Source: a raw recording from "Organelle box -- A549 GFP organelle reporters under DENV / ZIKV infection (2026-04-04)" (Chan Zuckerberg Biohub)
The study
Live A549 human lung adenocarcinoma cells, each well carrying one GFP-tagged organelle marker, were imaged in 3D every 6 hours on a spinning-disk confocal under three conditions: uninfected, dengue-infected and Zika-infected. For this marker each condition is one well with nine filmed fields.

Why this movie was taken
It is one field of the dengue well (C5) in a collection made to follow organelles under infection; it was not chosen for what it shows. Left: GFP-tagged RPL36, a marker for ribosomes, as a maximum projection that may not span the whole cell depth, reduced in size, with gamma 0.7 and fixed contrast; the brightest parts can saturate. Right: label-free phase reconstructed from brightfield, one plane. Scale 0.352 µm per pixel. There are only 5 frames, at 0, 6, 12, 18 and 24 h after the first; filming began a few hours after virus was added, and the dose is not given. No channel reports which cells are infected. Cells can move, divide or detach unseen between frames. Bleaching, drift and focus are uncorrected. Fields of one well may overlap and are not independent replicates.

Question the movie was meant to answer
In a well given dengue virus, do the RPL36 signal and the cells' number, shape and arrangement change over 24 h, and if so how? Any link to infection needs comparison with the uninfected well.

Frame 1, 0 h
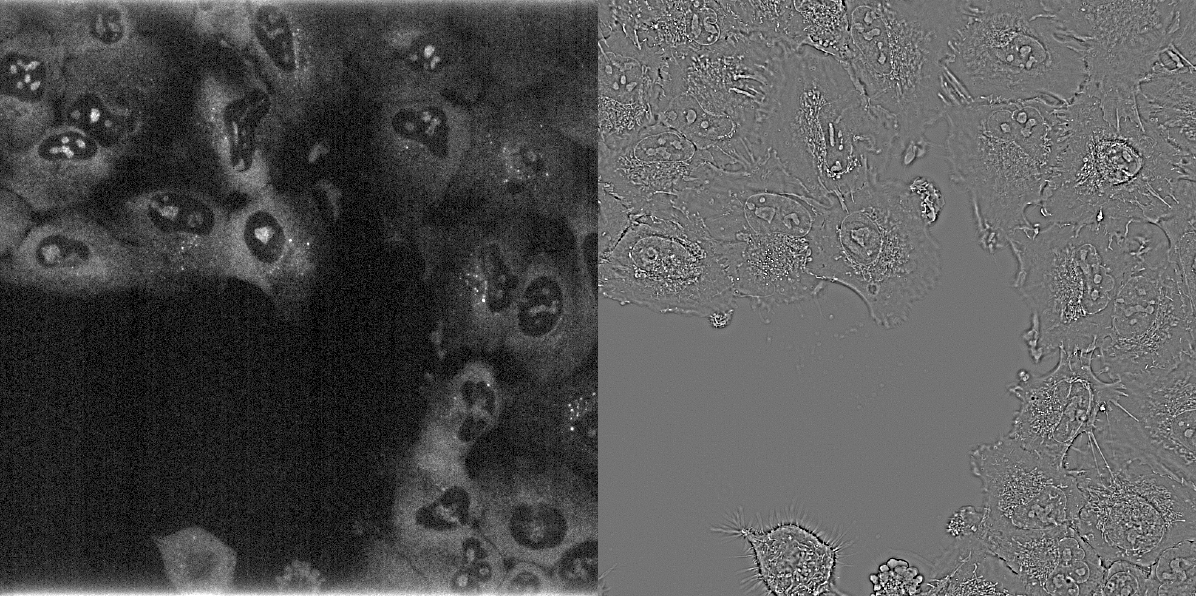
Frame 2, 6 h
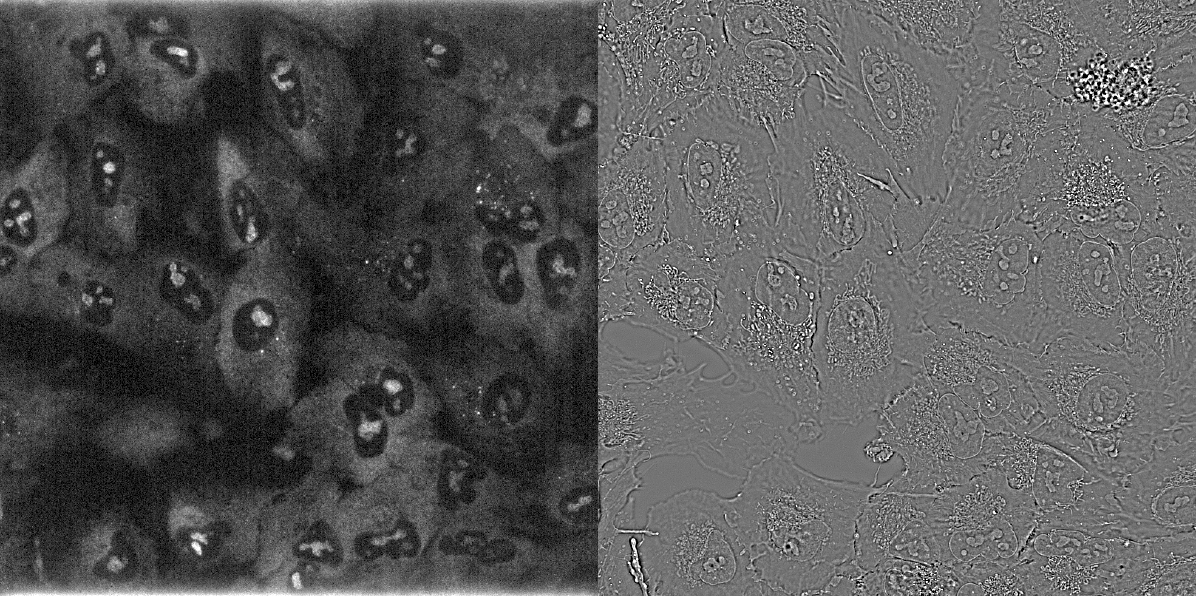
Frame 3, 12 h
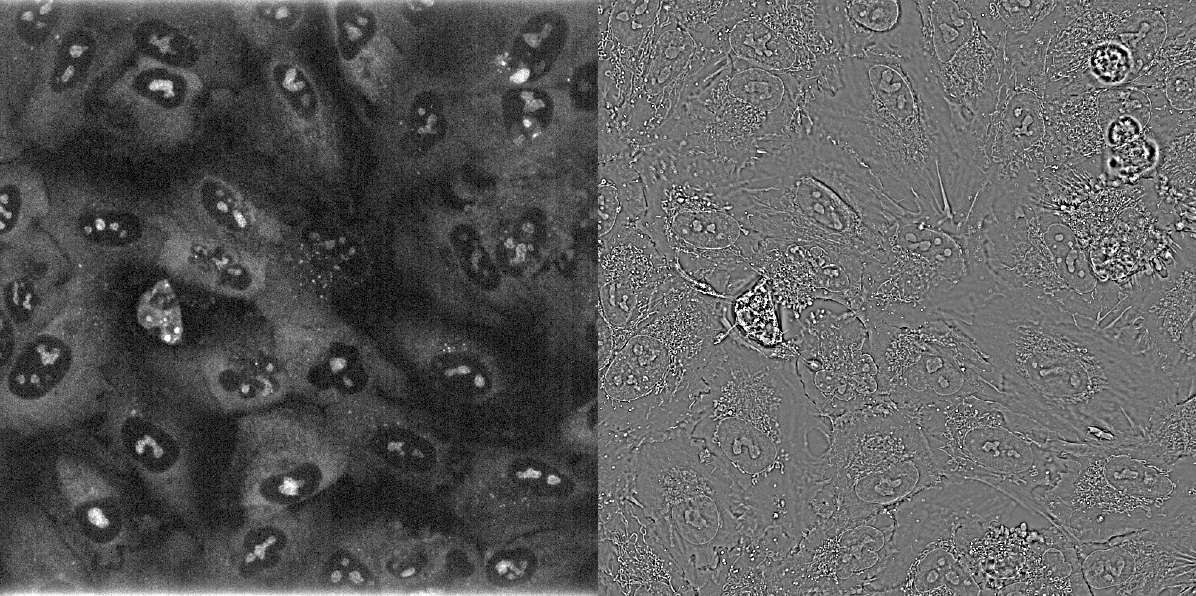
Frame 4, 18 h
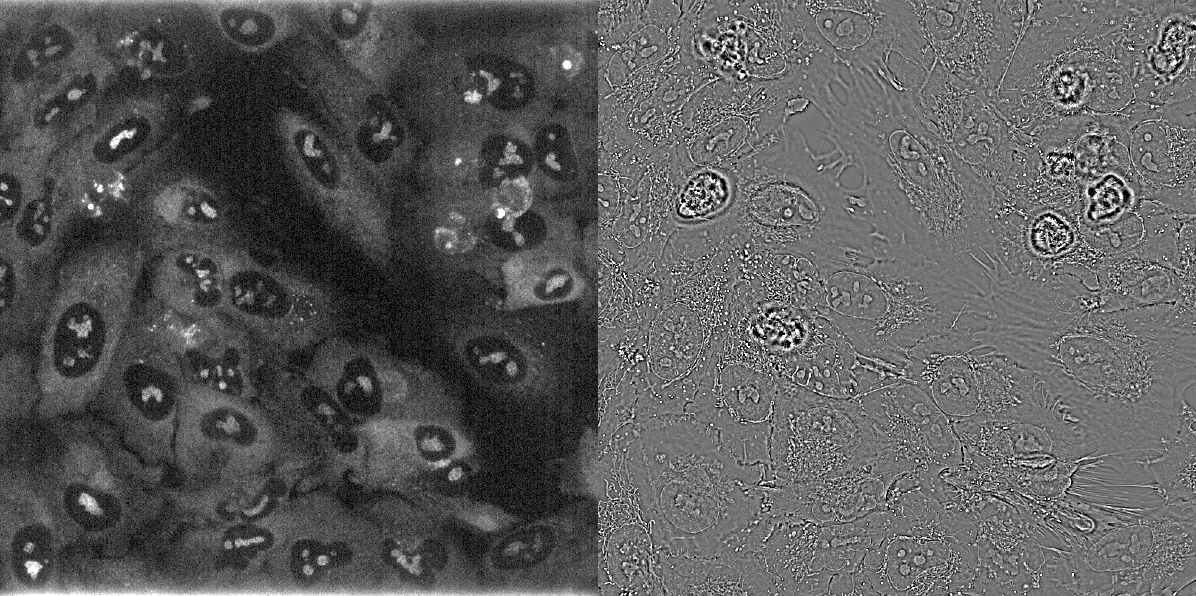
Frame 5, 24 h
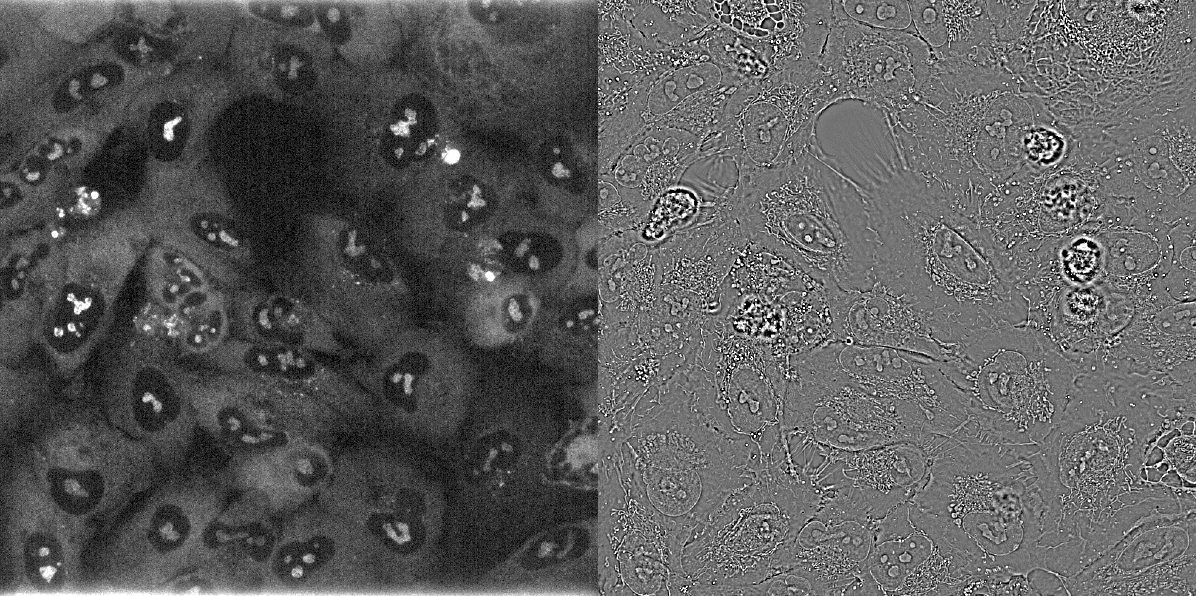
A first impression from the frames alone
A cell's nucleus appears as several separate RPL36-poor compartments, most with their own nucleoli, inside one rounded cell outline. Seen: at 24 h one pear-shaped RPL36-bright outline encloses several dark compartments separated by cytoplasm-like signal, and most contain bright bodies of nucleolar brightness. At 18 h the nearest candidate had one lobed nucleus with nucleoli. Established: nucleoli re-form where nuclei carry active rDNA, and apoptotic fragments usually do not keep organised nucleoli. Inference: nucleolus-like bodies in most compartments favour multi-micronucleation after a faulty mitosis or slippage, or a deeply indented nucleus, over apoptosis. A mitosis would fit unseen in the 6 h interval. Identity between frames is not certain, and lobed nuclei also occur in uninfected fields.

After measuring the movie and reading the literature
Finely divided nucleus; milder ones without virus
At 24 h one lung cancer cell, or two touching cells, in the dengue well shows a nucleus divided into two main groups of dark lobes with nucleolus-like bodies; mostly less finely divided nuclei of the same kind occur in the uninfected well, and nothing here ties it to dengue.

First, the missing tests. Whether the lobes connect needs the z-stack with a DNA or lamin label; whether a mitosis happened needs shorter intervals; whether dengue matters needs an infection label and more than one well per condition. None can be run here, so cause and mechanism are untested.

What is there. At 24 h one pear-shaped outline, flat in phase, holds RPL36-poor lobes beside a phase-dense corpse. At half the cytoplasmic signal there are seven dark basins; from 0.75 to 0.85 the main area merges into two groups of about 90-114 and 132-172 square micrometres. The septum between them reaches cytoplasmic brightness (1.18-1.23), but walls inside the groups are fainter (0.8-0.98) or cross bright bodies. Two groups are shown; seven compartments are not. Bright bodies are as bright as nucleoli of neighbours; the clearest lobe has none inside. A maximum projection could produce part of this, because two overlapping cells or one folded nucleus would look alike.

Is it new at 24 h? A lobed nucleus lies nearby at 12 and 18 h, and two are candidate predecessors at 18 h. Correlation between frames is too weak to link them.

Does it occur without virus? Similar but mostly less divided nuclei were seen in 3 of 3 uninfected fields opened, two with separate phase-outlined parts carrying nucleoli. Shuffled scoring of 46 candidates gave 5 clear cases, 3 dengue and 2 uninfected; with doubtful ones, 8 and 6. Shuffled frame-4 tiles gave 1 clear case, in dengue, and 2 doubtful ones, both uninfected. These are cell-frames, some perhaps repeats, and the detector misses visible cases. They show neither enrichment nor equality. Against my reading, the target is more finely divided than all five comparators at the half-cytoplasm cut: 11 pieces against 3-5 (crude regions). One uninfected object comes close at a cut of 0.6 (10 against 11). So the uninfected well shows the kind, but not clearly the degree.

Explanation. The object is most likely an extreme of the lobed and multi-part nuclei seen in this A549 line (inference, about 0.7), in one cell or two. Apoptotic fragmentation is unlikely because the corpse is separate and the lobes carry nucleolus-like bodies. Faulty mitosis is possible and unobserved.

Literature. The record reports no results. Nearest is PMC8035210, on multi-compartment nuclei after mitotic error; PMC13672370 covers slippage, and PMC5180086 Zika in neural progenitors. PMC6199859 reports polynucleated giant A549 cells under staurosporine but not in untreated cultures. What remains is one unexplained object, not a new phenomenon.

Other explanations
Items 1-3 are structural alternatives that can each fit the main explanation; the rough likelihoods overlap.
1) Two touching or overlapping cells, each with a lobed nucleus (about 0.35). For: two groups with a cytoplasm-level septum; two lobed nuclei nearby at 18 h. Against: no cell border seen between the groups in phase.
2) Division between 18 and 24 h, giving two daughters or one binucleate cell with micronucleated parts (about 0.35). For: by my reading one more nuclear group than at 18 h. Against: no mitosis seen; matching is ambiguous.
3) One continuous, deeply indented nucleus in projection (about 0.2). For: internal walls 0.8-0.98x, gone by 0.75x. Against: the septum at 1.18-1.23x, although cytoplasm above a thin bridge could also brighten a projection there.
4) Apoptotic fragments or engulfed corpse (about 0.07). For: a corpse lies alongside. Against: distinct phase texture; lobes carry bodies of nucleolar brightness.
5) Dengue-caused nuclear division defect (about 0.07). For: the most divided object found is in the dengue well. Against: the form occurs in the uninfected well. Untested per cell; one well per condition.

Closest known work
Nearest, opened in passages: PMC8035210, live tracking of cells with several nuclear compartments after mitotic errors. Same nuclear form; differs in that a CENP-E inhibitor induced it and there was no virus.
PMC13672370 (passages): mitotic slippage gives deformed nuclei of lower solidity; differs in RPE-1/BJ/HCT116 cells and induced slippage.
PMC6199859 (passages): staurosporine gives polynucleated giant A549 cells. Same line; differs in drug and giant size. It reports a significant polynucleated fraction in treated but not untreated cultures, which goes somewhat against a common background in A549, though its cells are much larger.
PMC5180086 (passages): Zika raises abnormal mitoses and micronuclei in human neural progenitors; differs in virus and cell type.
PMC6910827 (opened): micronuclei model; no mention of nucleoli found.
PMC7354628 and PMC3966871 (abstracts only): dengue and nucleoporins; dengue proteome in A549.
Left as new: only that such a nucleus was seen with an RPL36 marker in a dengue-treated well. No biological claim is left as new.

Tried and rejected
First cluster detector: 116 hits, mostly background and edges; rejected. Stricter version failed on saving; with at least four compartments it gave 46 candidates. It finds the target and some noise but misses the uninfected_7 and uninfected_6 frame 5 cases, so it gives no rate. Scoring was mine, after I had seen frames 3 and 5 of the other fields. Image registration: too weak. Automatic areas at 24 h merged with gaps. Threshold sweep on comparators: did not support my first wording that uninfected nuclei match the target; wording narrowed. Second shuffled check on frame 4: whole-tile viewing, few cases. Not possible here: z-stack, DNA or lamin label, infection label, shorter intervals.

